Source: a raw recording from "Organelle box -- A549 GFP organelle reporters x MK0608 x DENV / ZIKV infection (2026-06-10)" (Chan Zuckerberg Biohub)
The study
Live A549 human lung adenocarcinoma cells carrying one GFP organelle marker and one mCherry virus reporter were imaged every 6 h on a spinning-disk confocal, uninfected or infected with dengue or Zika virus, with MK-0608 (an inhibitor of viral genome replication) or its solvent DMSO.

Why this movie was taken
It is one field of well 02, uninfected with DMSO, a control without virus or drug. The other conditions filmed with this marker are uninfected plus MK-0608, and Zika virus with DMSO or MK-0608. Top left: GFP-tagged G3BP1, a stress-granule marker (maximum projection, which may not span the cells' whole depth). Top right: label-free phase, one plane. Bottom left: mCherry reporter pAL17, a Zika translocation sensor; from general knowledge, such sensors are anchored in the endoplasmic reticulum and move into the nucleus when cut by the viral protease. Bottom right: merge, GFP green, mCherry magenta. Four frames, 0, 6, 12 and 18 h after the first; 0.352 µm per pixel. Display gamma is 0.7, contrast is fixed and the brightest parts can saturate. Bleaching, drift and focus are uncorrected. Cells can move, divide or detach unseen between frames.

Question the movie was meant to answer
The record states none; as a control, how do the distributions of G3BP1 and the sensor, and the cells themselves, look over 18 h without virus or drug?

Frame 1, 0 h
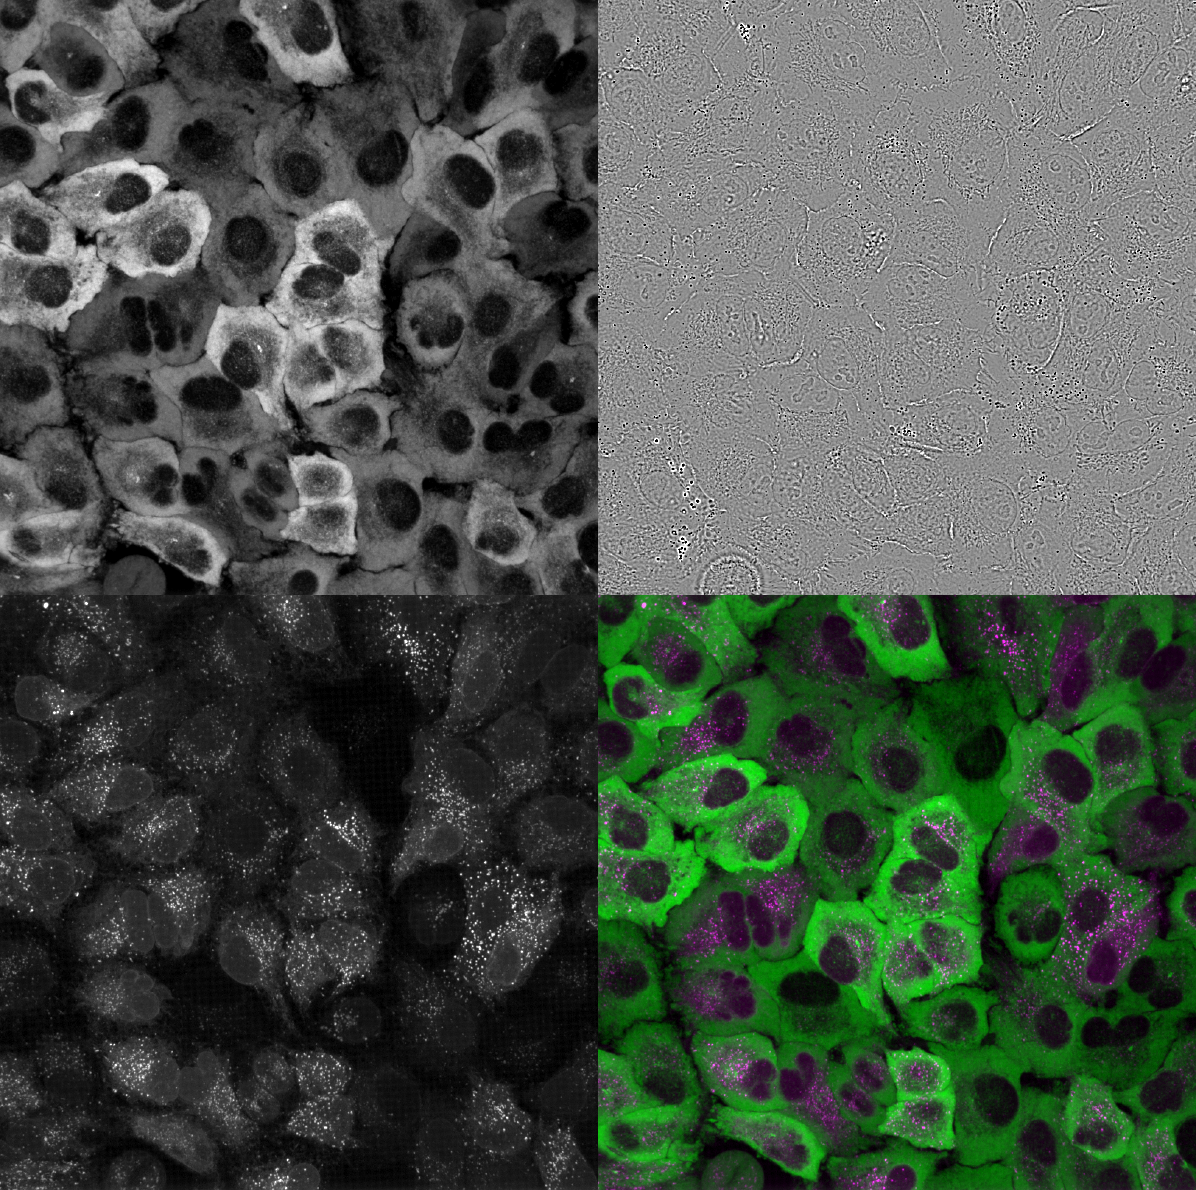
These A549 cells form a nearly confluent epithelial sheet with no virus or drug, so the movie probes their resting state. G3BP1 is an RNA-binding protein that normally stays dispersed in the cytoplasm. When stress stalls translation, mRNA released from polysomes lets it condense into stress granules [PMC10824102]. The Zika sensor should stay tethered to the ER unless viral protease frees its mCherry to enter nuclei.

The cells look largely unstressed: G3BP1 fills the cytoplasm smoothly and is largely excluded from nuclei. Some cells hold one or two bright specks beside the nucleus, too few for a typical stress-granule response; they may be small aggregates. G3BP1 level varies severalfold between neighbours, probably because reporter expression differs.

The sensor's brightest signal is in perinuclear puncta. These may be lysosomes, where mCherry can be cut from its fusion partner and accumulate [PMC10085801], or clustered reporter. A dimmer haze fills the cytoplasm and overlies most nuclei, often with a faint rim, as ER and nuclear envelope above and below the nucleus could give. It is seldom brighter than the surrounding cytoplasm, and sets the baseline an infected-cell readout must exceed. Some cells show almost no sensor.

Several cells have paired or lobed nuclei, suggesting earlier division errors, though close neighbours can mimic a pair. Two small, matched, G3BP1-rich neighbours are probably recent sisters. One rounded cell at the sheet's lower edge is probably in metaphase: G3BP1 fills it evenly except for a thin bar, as condensed chromosomes seen edge-on would leave, and sensor puncta flank that bar.

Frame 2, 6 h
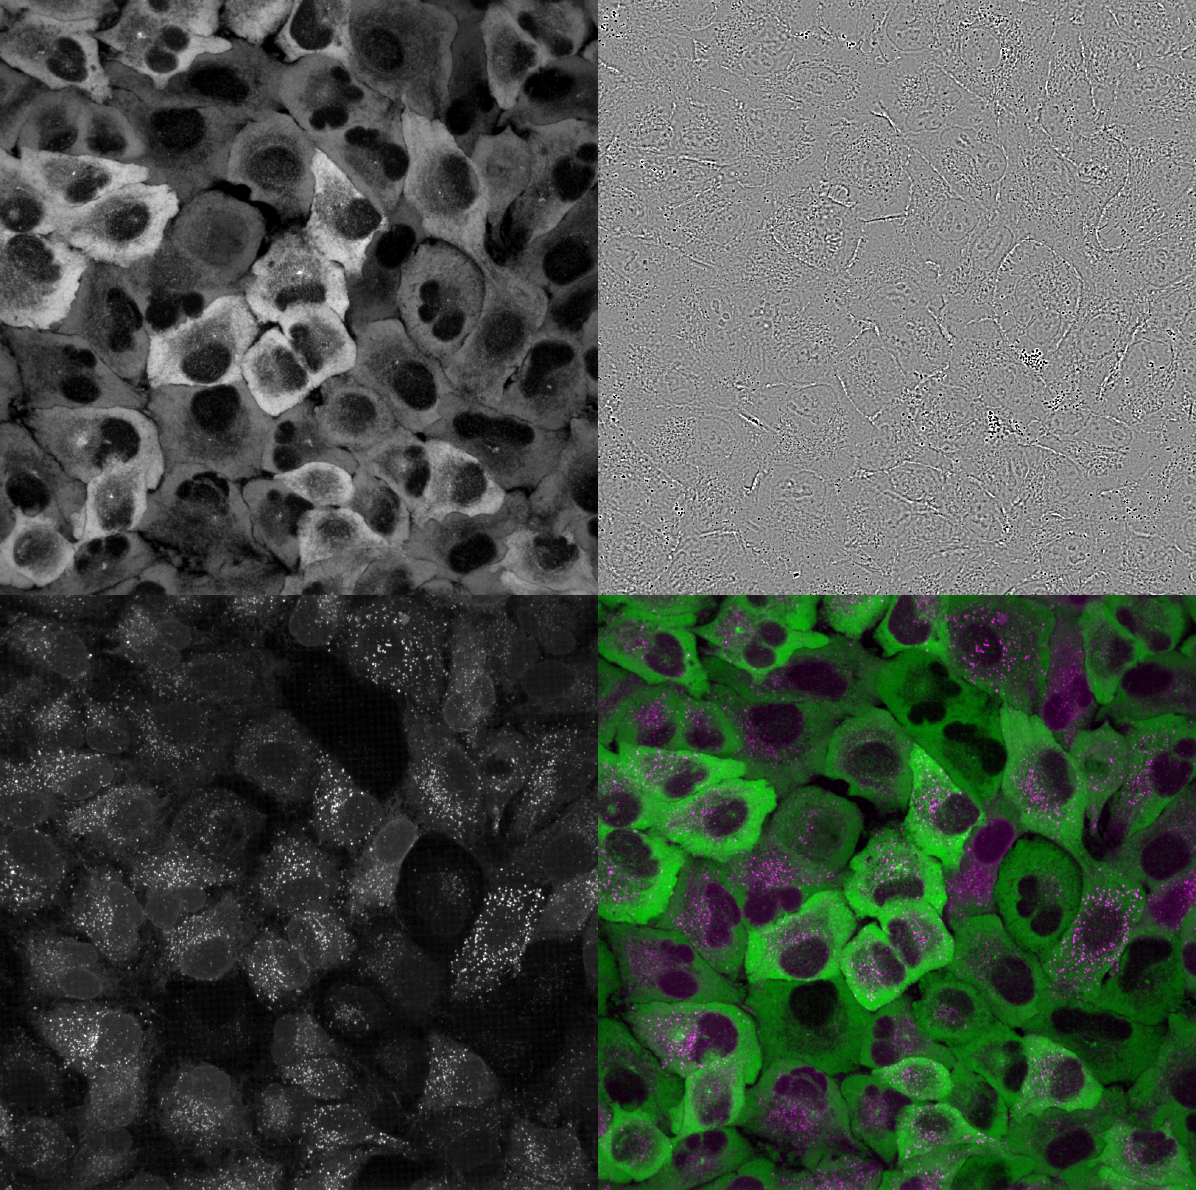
The uninfected sheet keeps dividing and rearranging, still without a stress response. In the G3BP1-rich cluster, the same five nuclei remain but their cells have shifted. Two nuclei that lay side by side are now well apart in separate cells, so they belonged to close neighbours. The likely sisters have also slid partly apart.

Two cells are probably in mitosis, when nuclear envelope breakdown lets cytoplasmic protein mix into the nuclear region. One above this cluster has rounded and lost most of its nuclear G3BP1 shadow; phase shows a compact, coarse clump inside it, probably condensed chromosomes. A second, smaller one beyond the cell with clustered nuclear lobes also lacks a nuclear shadow. It holds a short bar of reduced G3BP1, and the sensor is depleted from a wider zone around that bar. One sensor-poor cell now seems to be two, each with lobed nuclei, suggesting an unseen division. The earlier rounded cell at the lower edge is no longer recognisable; it may have divided, reflattened or detached. The cell with clustered nuclear lobes has spread, and its lobes have moved apart.

G3BP1 stays diffuse with only isolated specks. The sensor remains in perinuclear puncta, with the same faint haze over nuclei and no clear nuclear gain, as expected without viral protease.

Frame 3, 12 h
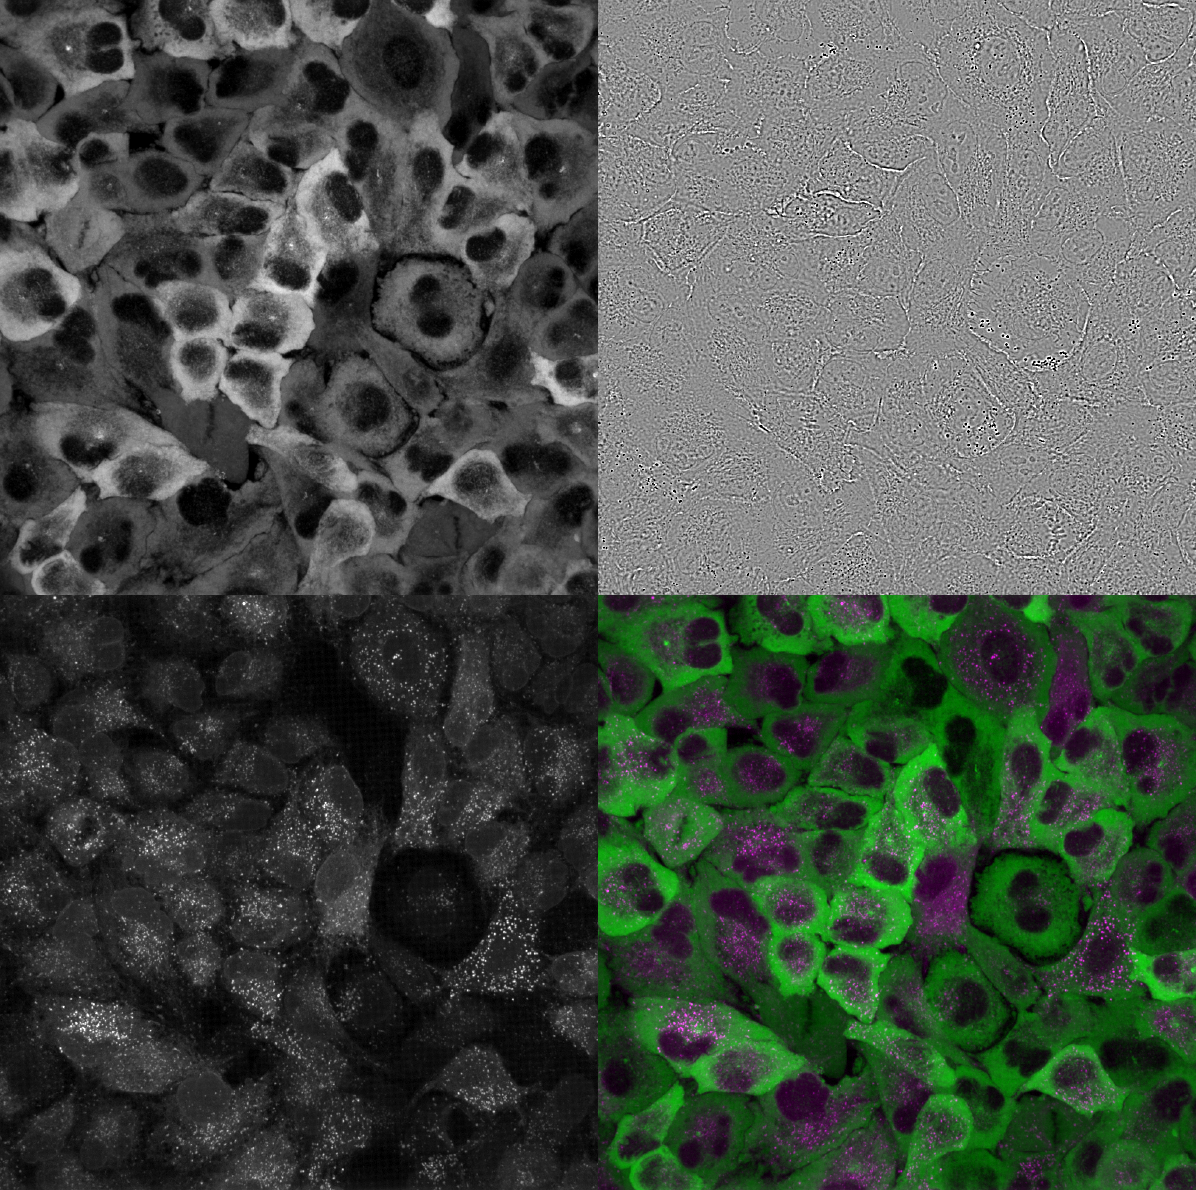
The uninfected cells are still cycling. Three cells, one at the left of the sheet, one just below the G3BP1-rich cluster and one lower right, have lost their nuclear G3BP1 shadow and show a thin dark bar instead. These are probably metaphase plates seen edge-on: condensed chromosomes exclude G3BP1 while the open nuclear region fills with it.

The dividing cells also test where the sensor sits. In the left and lower-right cells, G3BP1 fills the zone around the plate, but both puncta and diffuse sensor are depleted there, about three- to fourfold below the surrounding cytoplasm. In other dividing human cells, the spindle lies in a zone largely cleared of membranes, with ER packed around it [PMC9066052]. A mostly membrane-bound sensor fits this better than freely soluble mCherry would.

The G3BP1-rich cluster now has about six cells rather than five. Two small neighbours where one larger cell lay are probably daughters of an unseen division. The mitotic candidate above the cluster is no longer rounded; interphase cells occupy that area, so it may have divided.

The sensor-poor cell with clustered lobes now shows two nuclear masses and a dark gap around its ragged edge, suggesting it has pulled away from neighbours.

G3BP1 remains diffuse, without stress-granule showers even in mitotic cells, and the sensor shows no clear nuclear shift.

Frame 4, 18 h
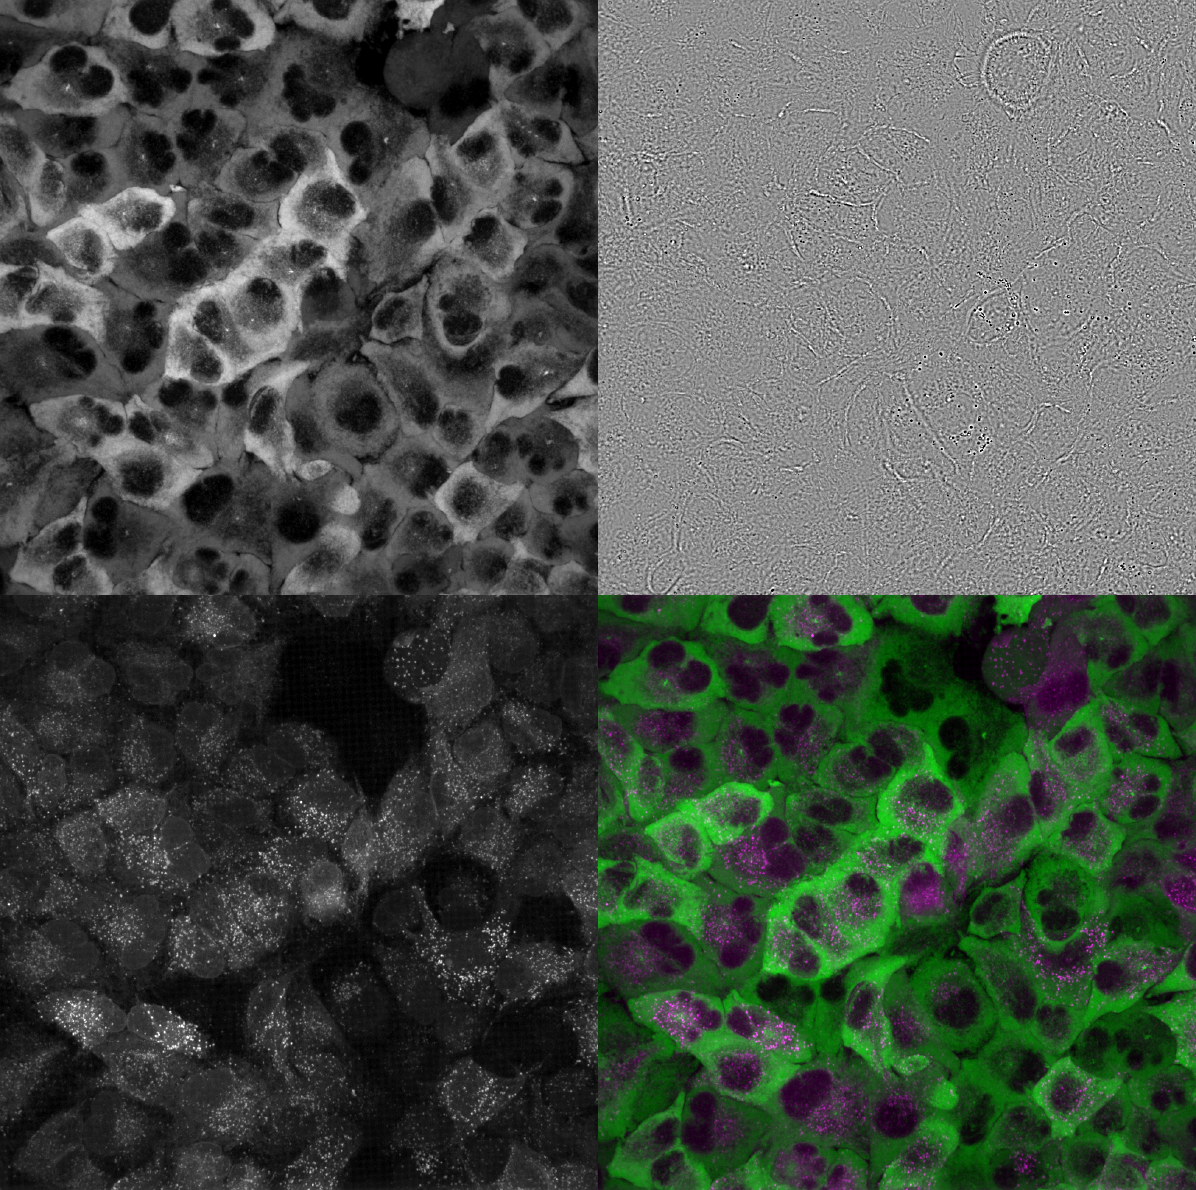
The uninfected sheet is more crowded and has probably completed more divisions, though no metaphase plate is visible now. All three earlier plates are gone, so those cells have probably moved on. Where the one below the G3BP1-rich cluster lay, small nuclei now sit in equally sensor-poor, G3BP1-dim cytoplasm, probably in its daughters. Where the left one lay, two adjoining cells could be its daughters, though their stronger G3BP1 leaves this uncertain. Near the lower left, two neighbours both dense in sensor puncta lie where one such cell was, suggesting an unseen division that shared the puncta out.

The two-nucleus cell that had pulled away is narrower and again enclosed by neighbours, so it was not simply detaching. Near the upper edge, a large puncta-bearing cell, probably the broad one there earlier, has rounded up beside a newly opened gap, with a strong phase rim and no clear nuclear shadow. Mitosis would explain this, but no plate is visible, and its low G3BP1 signal also fits a cell lifting off or dying.

G3BP1 stays diffuse with isolated specks, showing no sustained stress. Sensor haze still overlies most nuclei, usually no brighter than the nearby cytoplasm, much as before, so viral protease is not needed for it.

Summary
These uninfected A549 cells keep moving and dividing, and neither reporter leaves its resting state. G3BP1 normally condenses with mRNA released when stress halts translation [PMC10824102]; here it stays diffuse in the cytoplasm and largely outside nuclei at all four times. The sensor, which needs viral protease for its intended release, remains mainly in perinuclear puncta, with a dim haze in the cytoplasm and over most nuclei.

At 0 h the sheet is nearly confluent and one rounded cell holds a probable metaphase plate. By 6 h neighbours have slid past each other, and two other cells are probably in mitosis. At 12 h three cells show thin bars that exclude G3BP1, probably metaphase plates, and the G3BP1-rich cluster has about six cells instead of five. By 18 h those bars are gone, probable daughters occupy some of the sites, and the sheet is more crowded, though a gap has opened near the upper edge. A cell that retracted at 12 h is again enclosed by neighbours. A cell rounded beside the new gap at 18 h could be dividing or detaching. No division was caught from start to finish.

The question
The movie answers this partly. All four frames show diffuse cytoplasmic G3BP1 with only isolated specks, and a mainly punctate sensor with no sheet-wide move into nuclei. Typical nuclear sensor signal stays at about 0.8 of that just around the nucleus from 0 to 18 h. The reporters can respond: in two Zika-infected, solvent-treated fields at 18 h, about half the measured nuclei exceed 1.5 times their surroundings, against none here, and many cells fill with G3BP1 granules. A related protease reporter in A549 cells also stays cytoplasmic without virus and becomes nuclear with Zika [PMC5850402]. Here both reporters vary strongly between cells: some are G3BP1-rich, some nearly sensor-free. The cells remain cohesive and proliferative, most clearly from the probable mitoses at 0, 6 and 12 h and the crowding at 18 h.

Six-hour sampling could miss transient stress granules and prevents secure lineage tracking. Without an ER or nuclear marker, the sensor's compartment is unproven. One field cannot show solvent, drug or virus effects, which need the companion conditions.

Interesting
First, many cells have lobed, paired or multiple nuclear profiles. In the sensor-poor cell that retracted, several clustered lobes at 0 h appear as two masses at 12 h. This may reflect division errors or nuclear deformation; I am confident of the shapes, not the cause, since overlapping cells can mimic them, and one apparent pair at 0 h already had a cell border between its nuclei. A DNA and lamin label with 5–10 min imaging would test it.

Second, dividing cells suggest the sensor is mostly on membranes. In one cell at 6 h and two at 12 h, G3BP1 fills the zone around the chromosomes but sensor is three- to fourfold depleted there, matching the spindle's largely membrane-free zone [PMC9066052]. The haze over interphase nuclei could then be ER and nuclear envelope above and below them. Two G3BP1-dim cells or lineages, one beside the G3BP1-rich cluster, keep a brighter haze over nucleus and cytoplasm from 0 to 18 h; host cleavage or failed membrane insertion remains possible. I am fairly sure of the depletion, less of the haze's location. Optical sections with an ER marker, mCherry blots and a cleavage-site mutant would test it.

Third, single G3BP1 specks often sit beside nuclei or between lobes, for example at 12 and 18 h. They could be centrosome-associated aggregates or small granules; my confidence is low. Staining for pericentrin, a second stress-granule protein and poly(A) RNA would distinguish these.

